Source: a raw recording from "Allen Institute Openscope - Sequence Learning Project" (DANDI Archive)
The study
Head-fixed mice on a running wheel passively watch three 2 s greyscale natural movie clips (A, B, C) while two-photon imaging records four visual cortical areas at two depths each. Random-order sessions come before and after training on the fixed sequence A-B-C. The collection was made to ask whether cortical neurons come to predict a learned sequence, and whether this is common to several areas.

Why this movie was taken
It is an unselected excerpt of a training session with no earlier one on record, 18 min in (repeats 177-187 of 500). Awake male mouse 686381, 119 days old, Cux2-CreERT2;Camk2a-tTA;Ai93(TITL-GCaMP6f); posteromedial visual cortex (PM), 278 µm deep. GCaMP6f in upper-layer excitatory neurons brightens when a cell fires. Left: fluorescence, fixed contrast. Right: dF/F against each pixel's median in this clip, 0% black to +38% white. Flickering speckle is noise. 142 frames over 59.32 s (about 0.42 s apart), each averaging 4 raw frames, smoothed and shrunk; 1.21 µm per pixel. Motion-corrected by the authors; no bleaching correction. C is on at 0 s; A starts at 0.8 s, B at 2.8 s, C at 4.8 s, repeating every 6 s without gaps. Recorded running speed is 0 cm/s throughout.

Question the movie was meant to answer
Which cells, if any, change fluorescence during the repeated clips, when, and is there any relation to clip identity or order?

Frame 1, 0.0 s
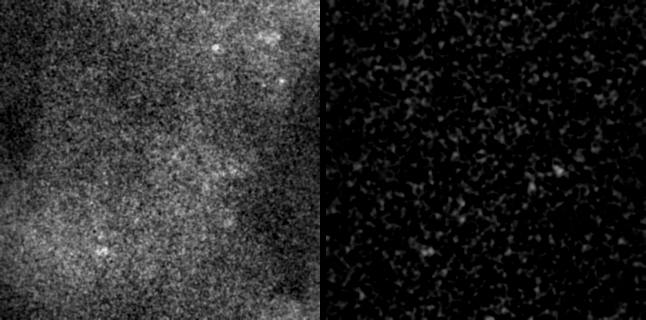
These are upper-layer excitatory neurons of PM, a higher visual area that receives input from primary visual cortex, held in a quiet, awake and stationary mouse. When such a cell spikes, calcium enters through voltage-gated channels and binds GCaMP6f. The signal rises quickly and fades over several hundred milliseconds, so at one image per 0.42 s a brief burst should fill one or a few frames, and single spikes may be missed. The surrounding neuropil, made of dendrites and axons, gives the diffuse glow, and the darker flanks are probably shadows of overlying vessels. Repeating A-B-C asks whether cells follow a clip's content or come to anticipate what comes next. With ten or so cycles, only responses recurring at the same phase will argue for clip locking.

Clip C is now on, and the population is mostly quiet: dF/F is near baseline almost everywhere. The likeliest active sites are a soma-sized spot right of centre, a weaker neighbour just below and to its left, and one at lower left. The first and last coincide with bright structures in the fluorescence, which favours cells over noise. The compact bright spots at upper right show no comparable rise, so they have high resting fluorescence rather than evident firing. One frame cannot link any of this to C.

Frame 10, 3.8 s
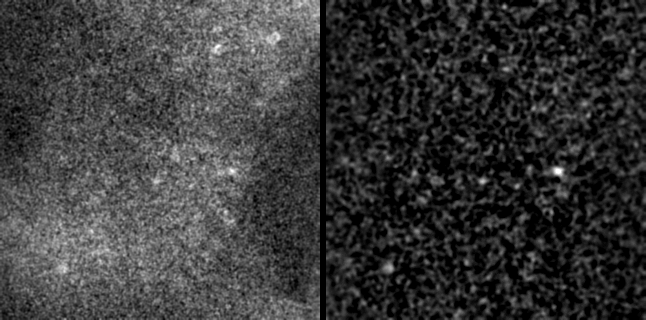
A few PM neurons fire one after another rather than as a group, which fits sparse upper-layer coding. One upper-left cell is silent at 0.4 s, bright at 0.8 s, fading at 1.3 s and near baseline by 1.7 s, as expected for a brief burst reported by GCaMP6f. The first bright image coincides with A's onset, so averaging leaves open whether its spikes fell in the last moments of C or in early A.

During A, a central cell and a lower-left neighbour flash at 1.7 s; the latter is not the lower-left site seen at 0.0 s. A thin process, probably a dendrite, also lights up from 1.3 to 2.1 s, apparently leading to a ring-like soma at upper right, so that bright cell is not simply silent as I suggested.

The right-of-centre cell from the first frame fires by 2.5 s, dims at 3.4 s, then brightens again at 3.8 s, during B. The central cell fires again as B begins, at 2.9 s. Both cells' activity spans clips, arguing against strict selectivity so far.

The field-wide rise during B is about as large over the dark vessel flanks as over bright tissue. Calcium in neuropil should add most where labelled tissue is brightest, so stray monitor light is the likelier source. Clip locking needs further cycles.

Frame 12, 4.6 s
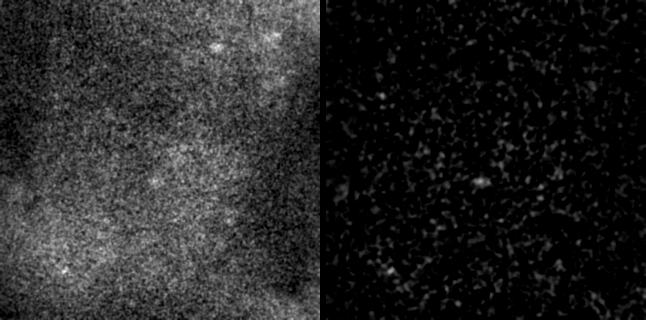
The right-of-centre neuron is ending its burst while clip B is still playing: its signal fades at 4.2 s and is near baseline by 4.6 s. Calcium is probably being pumped out and buffered after spiking stops, and the speed suits GCaMP6f. Since B's images change continuously, the cell may follow a feature within the clip, or its firing may be spontaneous.

The central neuron that fired in A and early B weakens at 4.2 s and recovers slightly at 4.6 s, just before C, so it probably spikes a little more as its earlier signal decays. A lower-left neuron, active at 3.8 s, is lost at 4.2 s and only faint at 4.6 s. The upper-right somata change outline between images, but their overall pattern is equally well preserved throughout, so there is little evidence for an axial brain movement.

dF/F also falls almost everywhere by 4.6 s, reversing the rise I noted during B. The loss is as large over the dark vessel flanks as over bright tissue, which again suits stray monitor light better than neuropil falling silent. It is not evidence of anticipation of C.

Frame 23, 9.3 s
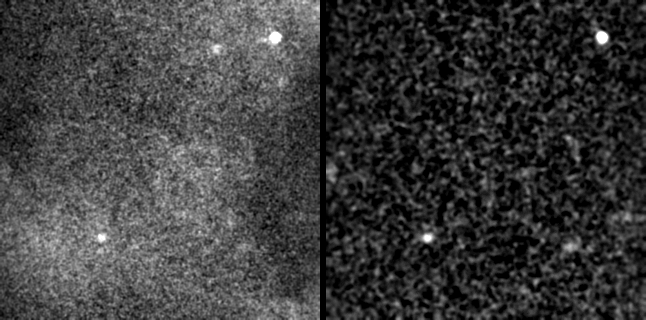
An upper-right PM neuron enters a long bout of firing, unlike the brief bursts so far. Its soma brightens weakly at 6.3 s, more at 6.7 s, and stays above the display ceiling from 7.6 to 9.3 s. GCaMP6f would decay sooner after one burst, so spiking was probably repeated, and a short bright stub beside the soma suggests calcium in a proximal dendrite. Firing starts late in C, before A at 6.8 s, and continues into B. That could be a response to C or anticipation of A, but the cell showed no comparable rise one cycle earlier, so spontaneous activity fits equally.

The upper-left cell active at 0.8 s and the pair at 1.7 s stay dark near the matching times, weakening the case for clip locking.

A lower-left neuron lights at 5.0-5.5 s, early in C, and again at 9.3 s in B, so it is not tied to one clip. Its jump stands well above its surroundings, so the field-wide rise cannot account for it. A lower-right soma also brightens faintly at 9.3 s, 0.5 s into B.

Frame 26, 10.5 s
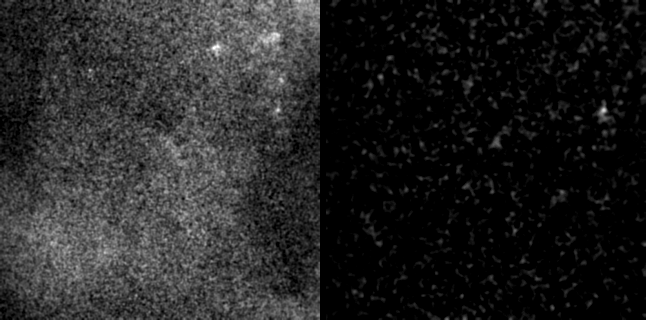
The upper-right PM neuron ends its long bout while B is still playing. Its soma is still above the display ceiling but smaller at 9.7 s, faint at 10.1 s and lost in the noise by 10.5 s, a decay that fits GCaMP6f once spiking stops. The lower-left neuron loses about half its signal over the same step, 9.3 to 9.7 s, and only disappears earlier because it was dimmer; the two cells began firing at very different times, so a shared ending need not mean a shared burst. The faint lower-right soma seen at 9.3 s is still up at 9.7 s, then fades.

Below the upper-right soma, a weak elongated signal at 10.1 s becomes a small spot at 10.5 s, perhaps calcium in a dendrite or a small part of a soma.

The field-wide fall now recurs: dF/F is high around 3.8 and 9.3-9.7 s, then low at 4.6 and 10.5 s, nearly the same phases of B. This weakens my random-movement explanation and suggests a clip-linked cause. The dark vessel flanks lose nearly as much as bright tissue, so monitor light reaching the detector is likelier than shared neuropil drive. The central and lower-left cells active at 4.6 s show no comparable activity now, so evidence for single-cell locking remains weak.

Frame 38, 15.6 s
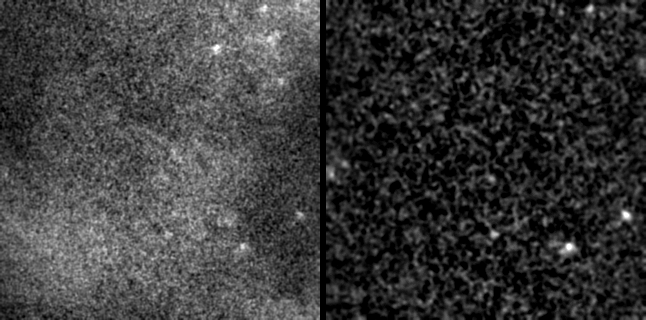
PM returns to sparse, brief firing after the long bout. Through clip C the population is nearly silent at 11.4 and 12.2 s. An upper-right neuron, well apart from the one with the long bout, then brightens at 12.6 s, just before A begins at 12.8 s, is already weaker at 13.0 s and is dark by 13.9 s. Its spikes therefore probably began in late C. No sustained bout recurs here, so the one begun in the previous C now looks more spontaneous than C-driven or anticipatory.

A lower-central neuron bursts at 13.5-13.9 s in A, together with the lower-left neuron that fired at 5.5 and 9.3 s. The lower-central cell is quiet at 14.7 s and flares weakly at 15.6 s in B, so it is not tied to one clip. Two lower-right neurons rise at 15.1 s and are brighter at 15.6 s. The inner one is the soma that brightened faintly at 9.3-9.7 s, so it has now fired about 0.3-0.9 s into two successive B clips and not between them, a first candidate for clip locking.

The field-wide signal is again high at this phase of B, a third time after 3.8 and 9.3-9.7 s, and rises about as much over dark vessel flanks as over tissue, strengthening monitor light as its source. It is also raised in early A, so it is not specific to B.

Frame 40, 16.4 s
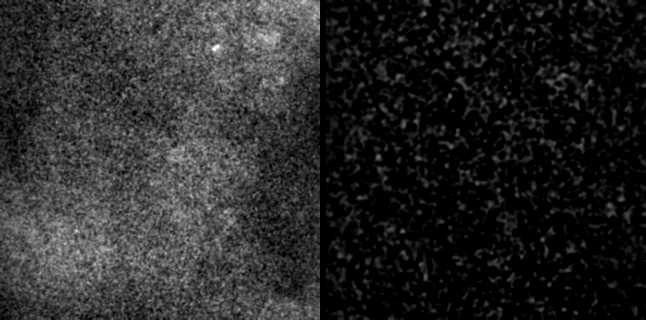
PM falls quiet in late B as two lower-right neurons lose their signal together. Both are bright at 15.6 s; by 16.0 s one keeps a faint soma-shaped remnant and the other is almost in the noise, and at 16.4 s neither is detectable. GCaMP6f can fade this fast after a few spikes, so two short bursts that started together at 15.1 s are explanation enough. The compact upper-right soma keeps its contrast against its surroundings across these images, which gives no support for an axial shift.

The field-wide fall recurs about 1.6 s into B, as at 4.6 and 10.5 s. Three matching cycles favour a clip-linked cause, and the loss is again similar in dark and bright tissue, as expected for monitor light. That light could not remove individual cells against their own surroundings, so the two somata dim through calcium clearance. With no neuron clearly active just before C, this cycle offers no sign of anticipation.

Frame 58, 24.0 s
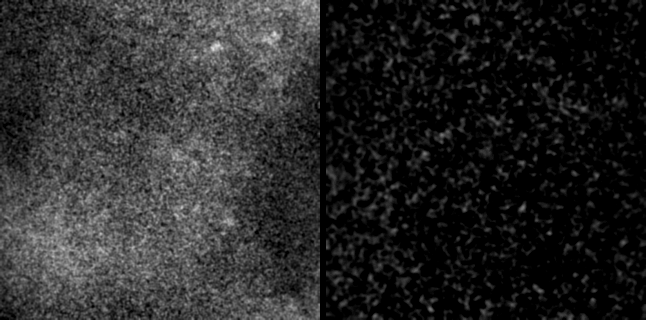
PM neurons keep firing in brief, scattered bursts, but two now recur near earlier clip phases. Early in C, at 17.2 s, a lower-right neuron flares above the display ceiling and fades within about a second, while a lower-left neuron, distinct from the one active at 5.5 s, fires at 17.2-17.7 s. The latter is dark at 24.0 s in the next C, so it shows no reliable locking.

The upper-right neuron of the long bout brightens again at 18.5 s, late in C, and is still up at 18.9 s as A begins, then gone by 20.2 s. Its long bout also started late in C, at 6.7 s, but it skipped the C between; the cell active at 12.6 s was a different one. Late-C drive or anticipation of A remains possible for two cycles of three.

The thin process leading to this region lights at 19.4-20.2 s, 0.6-1.4 s into A, nearly the phase at which it lit at 1.3-2.1 s.

A lower-right neuron flares at 21.5 s, 0.7 s into B. It is the inner soma of the pair at 15.6 s, active in a third consecutive B and in no other clip, which makes a B response likelier.

The field-wide rise and fall in B recurs a fourth time, high at 21.5 s and low at 22.7 s, again similar over vessel and tissue. Two small lower-left signals stand out in the trough, so local calcium is likely there.

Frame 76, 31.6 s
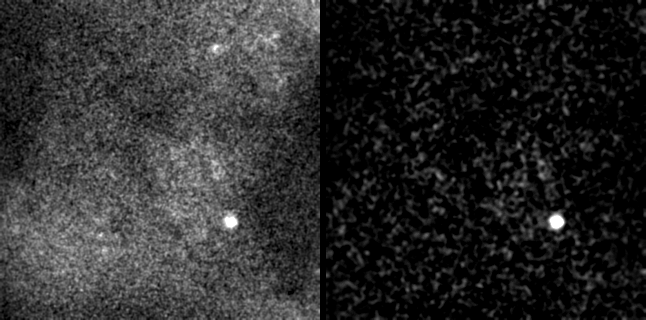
A lower-right PM neuron fires strongly across the C-to-A change, the first strong signal of this stretch. It is dim but visible in the fluorescence from 24.0 to 27.8 s, so it was in the plane and quiet. It is bright at 29.0 s, 0.2 s into C, weaker at 30.3 s, and brightest at 31.6 s, 0.8 s into A. GCaMP6f would have faded further after one burst, so the cell probably kept spiking or burst again. The same cell flashed at 17.2 s, also early in C, but not in the C between, nor in the previous early A, so an unreliable C response and a spontaneous bout both remain possible.

The lower-left neuron that fired at 5.0-5.5 s, also early in C, brightens with it at 29.0 s, then shrinks to a thin curved signal at 30.3 s, perhaps a soma rim or process, while an upper-left cell flares. The cells' separate courses argue against one focus shift.

The thin upper-right process lights faintly at 25.2 s, 0.4 s into A, its third appearance in that clip. The lower-right soma that fired in three successive B clips stays dark in this one.

The field-wide signal is very low late in A (26.5 s) and high by 0.5-1 s into B (27.3-27.8 s), a fifth rise in B, with no single cell standing out then.

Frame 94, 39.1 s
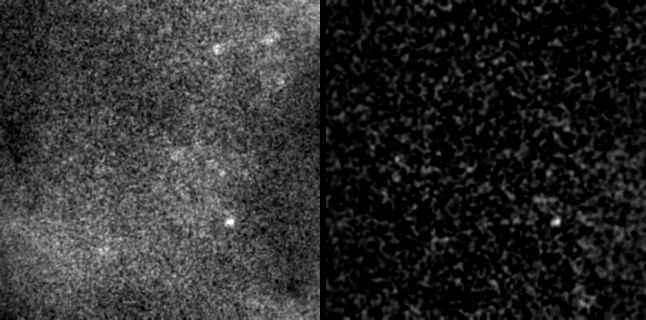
The lower-right PM neuron fires again in clip A, its second consecutive A with strong activity. Its bout stays above the display ceiling through A and into early B, leaves a weak, compact remnant at 34.1 and 35.3 s, and is lost by 36.6 s, late in C. The soma is bright again at 37.9 s, 1.1 s into A, and faint at 39.1 s, early in B. Calcium was cleared between the two peaks, so renewed spiking is likelier than one long decay. Two matching cycles make an A-related response possible, but the cell's bursts in early C and its silence in the preceding A still fit clustered spontaneous firing.

Other cells fire briefly. The lower-left neuron active at 17.2 s in C returns at 33.2-33.7 s in B, so it is not clip-specific. A top-right soma flares at 33.7-34.1 s and again at 35.8 s in C. A neuron just beside the lower-right cell is bright at 37.4 s, one image before that cell's second bout, and fades as its neighbour rises. The lower-right soma that fired in three early B clips misses a second one.

The field-wide signal is high early in C (35.3 s) and very low late in C (36.6 s), so the rhythm is not confined to B. The lower-right cell has already decayed against its own surroundings by 35.8 s, before that low, so neither focus nor brightness is needed to explain its loss.

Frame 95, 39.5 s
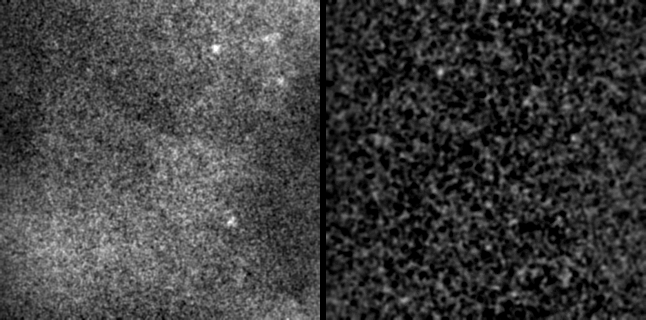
The lower-right PM neuron finishes its second A-associated bout just after B begins. Its dF/F signal, a compact remnant 0.3 s into B, is lost in the noise by 0.7 s, while its soma stays visible but dimmer in the raw fluorescence. The cell has therefore probably not left the focal plane. It loses signal while the surrounding tissue brightens, so field-wide dimming cannot explain it either. The likeliest cause is calcium being cleared after spiking stops.

The field-wide signal rises again in early B, for the sixth time near this phase, without any strongly active soma. The rise over the dark vessel flanks is almost as large as over the brightest tissue, which fits monitor light reaching the detector better than shared neuropil input. A small spot left of the upper bright soma is too weak and brief to call firing.

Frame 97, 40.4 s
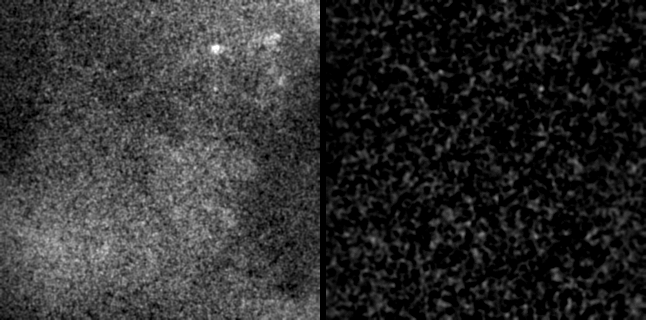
PM stays quiet through the later part of B, with no neuron showing a convincing calcium rise. The field-wide signal is still moderate at 40.0 s and drops at 40.4 s, 1.6 s into B. Falls at nearly this phase were also noted at 4.6, 10.5, 16.4 and 22.7 s, and this one is again as large in the dark vessel flanks as in bright tissue, so clip-linked monitor light gains support.

The lower-right soma completes its decay. It is still above its resting contrast at 40.0 s and back among its resting values by 40.4 s, where single images of this dim, quiet cell are barely distinguishable from background. The upper bright soma stays sharp and keeps its contrast, so nothing requires an axial shift: calcium clearance down to a faint resting level is enough. Nothing here suggests anticipation of C.

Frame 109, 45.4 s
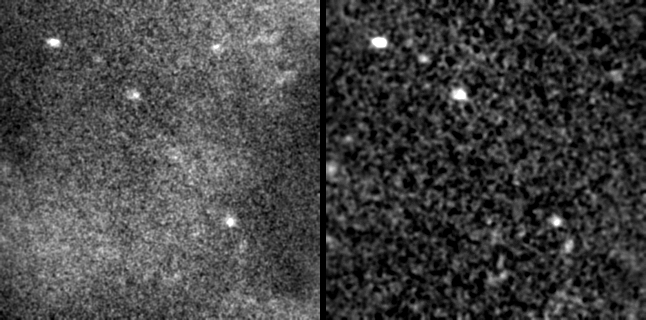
PM moves from quiet to several neurons firing on separate schedules, led by the same lower-right neuron in its third consecutive A. This cell is near baseline at 42.1 s, but above the display ceiling by 42.5 s, about 0.3 s before A starts. It dips at 43.3 s, is largest at 43.8 s, and fades by 45.4 s in B. So long a signal implies repeated spiking. It dims while the field brightens, so a brightness change cannot explain the decay. Activity has now filled three successive A clips, but onsets range from early C to late C to well into A, so A's content cannot have started this bout. Anticipation of A is possible here, though clustered spontaneous bouts fit the scattered onsets better.

An upper-left neuron, faint at 42.9 s, flares at 44.6 s and strengthens into B, when a neighbour toward the centre joins it. Just below the lower-right cell, the soma that fired in three earlier B clips and skipped the next three brightens at 45.4 s, 0.6 s into B. That makes four of eight B clips, always at about this phase and never in A or C, a fair candidate for an unreliable response to B.

The field-wide signal is low late in A and high early in B again, but these somata rise far above their surroundings, so the apparent recruitment is real calcium.

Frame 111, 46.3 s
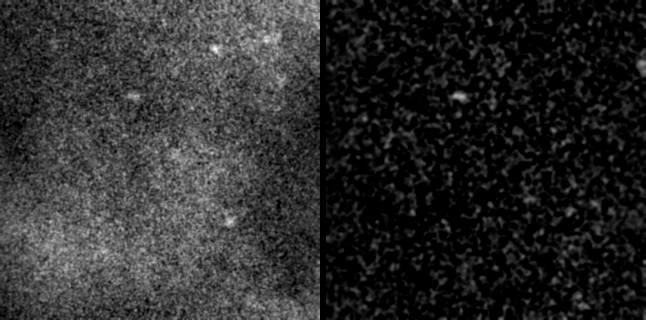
PM's burst of activity winds down while B is still playing, with neurons quieting at different rates. The upper-left cell, the strongest at 45.4 s, keeps only a weak signal at 45.9 s and is lost by 46.3 s. Its neighbour toward the centre stays bright through 45.9 s and still shows a weaker, flattened signal at 46.3 s. GCaMP6f is probably reporting calcium clearance after two bursts that ended at different times. Both cells were quiet at this phase of the previous B, so spontaneous firing fits at least as well as a response to B.

The lower-right cell keeps a small dF/F remnant at 45.9 s and reaches baseline by 46.3 s, while its soma remains visible in the raw fluorescence, so calcium clearance is enough to explain its decline. The soma below it, which joined in early B, also fades.

A soma-sized signal appears at the right edge at 45.9 s and fades. The field-wide fall recurs 1.5 s into B, and by 46.7 s the dark vessel flanks have lost nearly as much as bright tissue, another match for monitor light.

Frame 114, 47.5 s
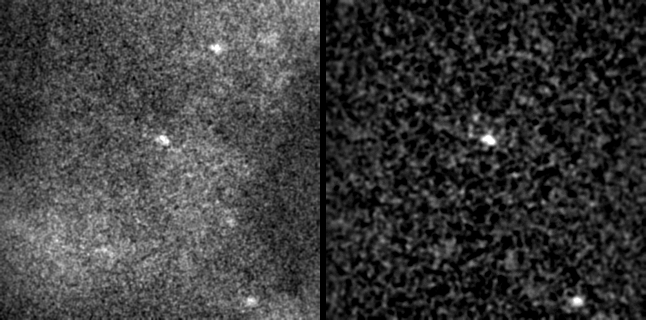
Two PM neurons begin firing early in C, after a lull at the end of B. A neuron near the lower-right border, below the cell with the long bouts, rises first, at 47.1 s (0.3 s into C), and is stronger at 47.5 s. A central neuron goes from undetectable to above the display ceiling between those two frames. Both somata stand out in the raw fluorescence, and their jumps far exceed the diffuse rise, so calcium influx from a burst of spikes is likelier than a brightness change. The timing allows a visual response to C, but the border neuron last fired at 21.0 s, early in B, and no comparable pair appeared at this phase of earlier cycles, so spontaneous firing remains plausible.

The neuron left of centre, active in B, keeps a small remnant through 47.1 s, then merges with the background, completing a slow decay.

Field-wide dF/F bottoms at 46.7 s and climbs in early C, as it was high at 35.3 s. That favours a source following several clips, not B alone.

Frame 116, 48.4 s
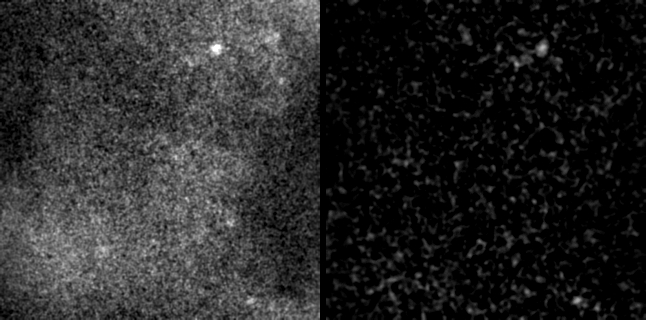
The two PM neurons that fired in early C fall quiet one after the other while C is still playing. The central cell collapses first, leaving only a faint smear by 48.0 s. The one near the lower-right border is still above the display ceiling then, but keeps just a weak spot at 48.4 s. Because they fade at different times, a single focus shift cannot explain both; calcium clearance after separate short bursts is likelier. At one image per 0.42 s, a loss within one frame is what GCaMP6f should show when a brief burst ends.

At 48.4 s, 0.4 s before A, the compact upper-right soma shows a modest dF/F rise while the field darkens, with weaker patches beside it. The structures around it keep their appearance, so new firing is likelier than an axial shift. The lower-right cell with the long bouts remains visible and quiet, so it shows no anticipatory rise yet.

The field-wide fall late in C resembles that at 36.6 s, and is equal over vessel flanks and tissue, adding to the case for light that follows several clips.

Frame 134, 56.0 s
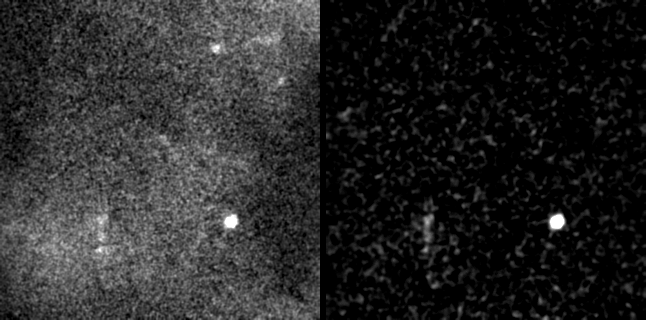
The lower-right neuron I tentatively related to A now breaks that pattern. At 49.6 s, 0.8 s into A, its soma is faint but in the plane and its dF/F shows no rise. It then fires in C, from 53.0 s, 0.2 s after C begins, is above the display ceiling at 53.4 s, and is still saturated at 54.7 s, just before A, and at 56.0 s, well into A. So long a signal implies repeated spiking, and it persists while the field dims, so brightness cannot explain it. Its bursts at 17.2 and 29.0 s also began early in C, but most C clips lack one. Clustered spontaneous firing fits better than an A response or anticipation.

The compact upper-right soma, rising at 48.4 s, goes above the display ceiling at 48.8-49.2 s as A begins, fades, and fires again at 53.4 s in C with a small neighbour. The lower-right border neuron, which fired in C at 47.1 s, is active again at 50.1 s in late A and 50.9-51.3 s in early B, so it is not C-specific. The central neuron fires again at 51.7 s in B. The soma with the recurring early-B signal is silent in this B.

The field is high in early C and low late in C, as before. The lower-left streak at 56.0 s could be a dendrite or a soma stretched by movement.

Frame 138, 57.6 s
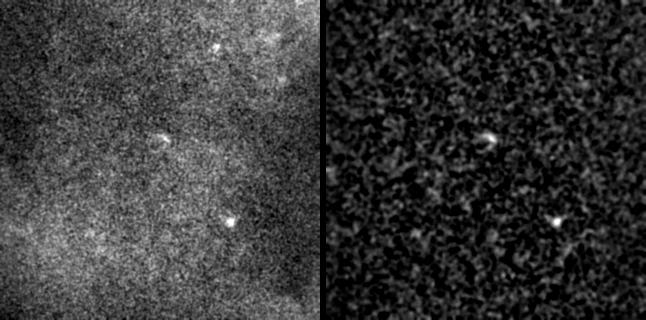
The lower-right PM neuron is winding down its long bout as A gives way to B at 56.8 s. Its soma stays above the display ceiling but shrinks steadily from 56.0 to 57.2 s, leaving a small bright core at 57.6 s. It fades while the field brightens, so calcium clearance after spiking has slowed or stopped is the likeliest cause. This is its fourth decline around the A-to-B change. Activity late in A may recur even though onsets vary, but with one silent A and a bout begun in C, clustered spontaneous firing remains plausible.

Just below it, the soma seen in earlier B clips brightens at 57.2 s, 0.4 s into B. It has now fired 0.3-1.1 s into five of the ten B clips and never clearly in A or C, the best somatic evidence so far for a response to a clip, though an unreliable one.

The central neuron that fired at 47.5 s in C and 51.7 s in B brightens as a crescent at 57.6 s, 0.8 s into B. The shape fits GCaMP6f in cytoplasm around a dark nucleus, and its C burst argues against strict B selectivity.

The field-wide low late in A and rise in early B recur. The lower-left streak is nearly gone by 56.4 s; movement is a weak explanation for it, since the lower-right soma stayed compact at 56.0 s.

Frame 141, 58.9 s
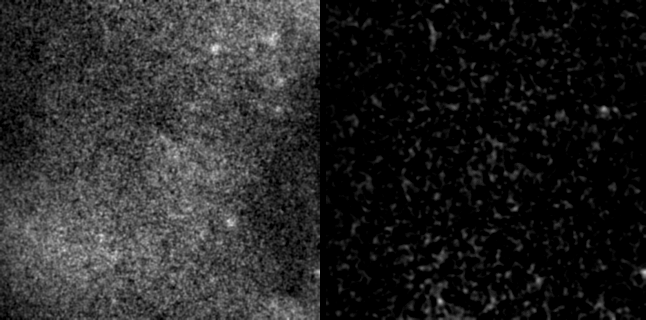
PM's brief bursts pass from cell to cell as B gives way to C at 58.8 s. The central neuron stays active through 58.5 s, then loses its signal by 58.9 s, while a neuron near the right border flares at 58.5 s and is already weak at 58.9 s. A cell at the lower-right edge stays bright across the change, so the activity does not end as one event.

The central cell's loss within 0.4 s suits GCaMP6f after a brief burst. Its crescent had become a compact blob by 58.1 s, which weakens my reading of cytoplasm around a dark nucleus. The lower-right neuron, by contrast, fades gradually to near noise by 58.5 s while its soma stays visible in the raw fluorescence, completing its long decay.

The right-border flare comes 1.7 s into B, at the place and phase of the small spot seen below the upper-right soma at 10.5 s. Two of ten cycles are too few to separate a late-B response from anticipation of C or chance. The field-wide fall in late B recurs, similar over vessel flanks and tissue, again fitting monitor light.

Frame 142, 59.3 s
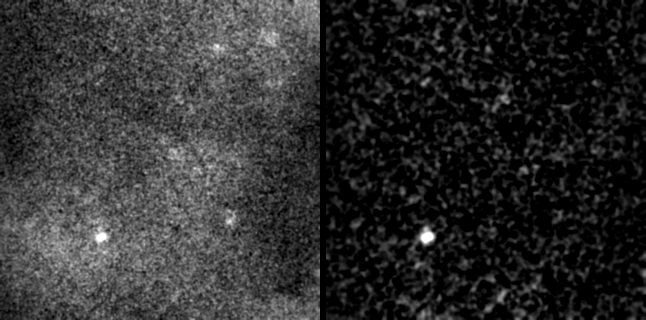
A lower-left PM neuron fires abruptly about 0.5 s into C. Its dF/F goes from undetectable at 58.9 s to above the display ceiling, and its soma becomes the brightest object in the raw fluorescence, where only a faint spot was visible before. So large a local jump fits calcium influx from a burst of spikes; a small stub above the soma may be proximal dendrite. The upper-right somata soften, so a slight axial shift is possible, but is unlikely to explain the whole rise. The same soma fired early in C at 5.0-5.5 and 29.0 s; the C burst at 17.7 s came from a neighbour about 15 µm away. It also fired at 9.3 s in B and 13.5 s in A, and most C clips lacked it, so a C preference is not established.

The right-border flare is gone and the lower-right-edge cell has nearly faded, while the field brightens modestly, as in earlier C clips.

The clip ends before this burst decays. Overall, it shows sparse bursts, a clip-linked brightness rhythm that looks like monitor light, and one lower-right soma that favours early B without firing in every cycle. Convincing anticipation is absent.

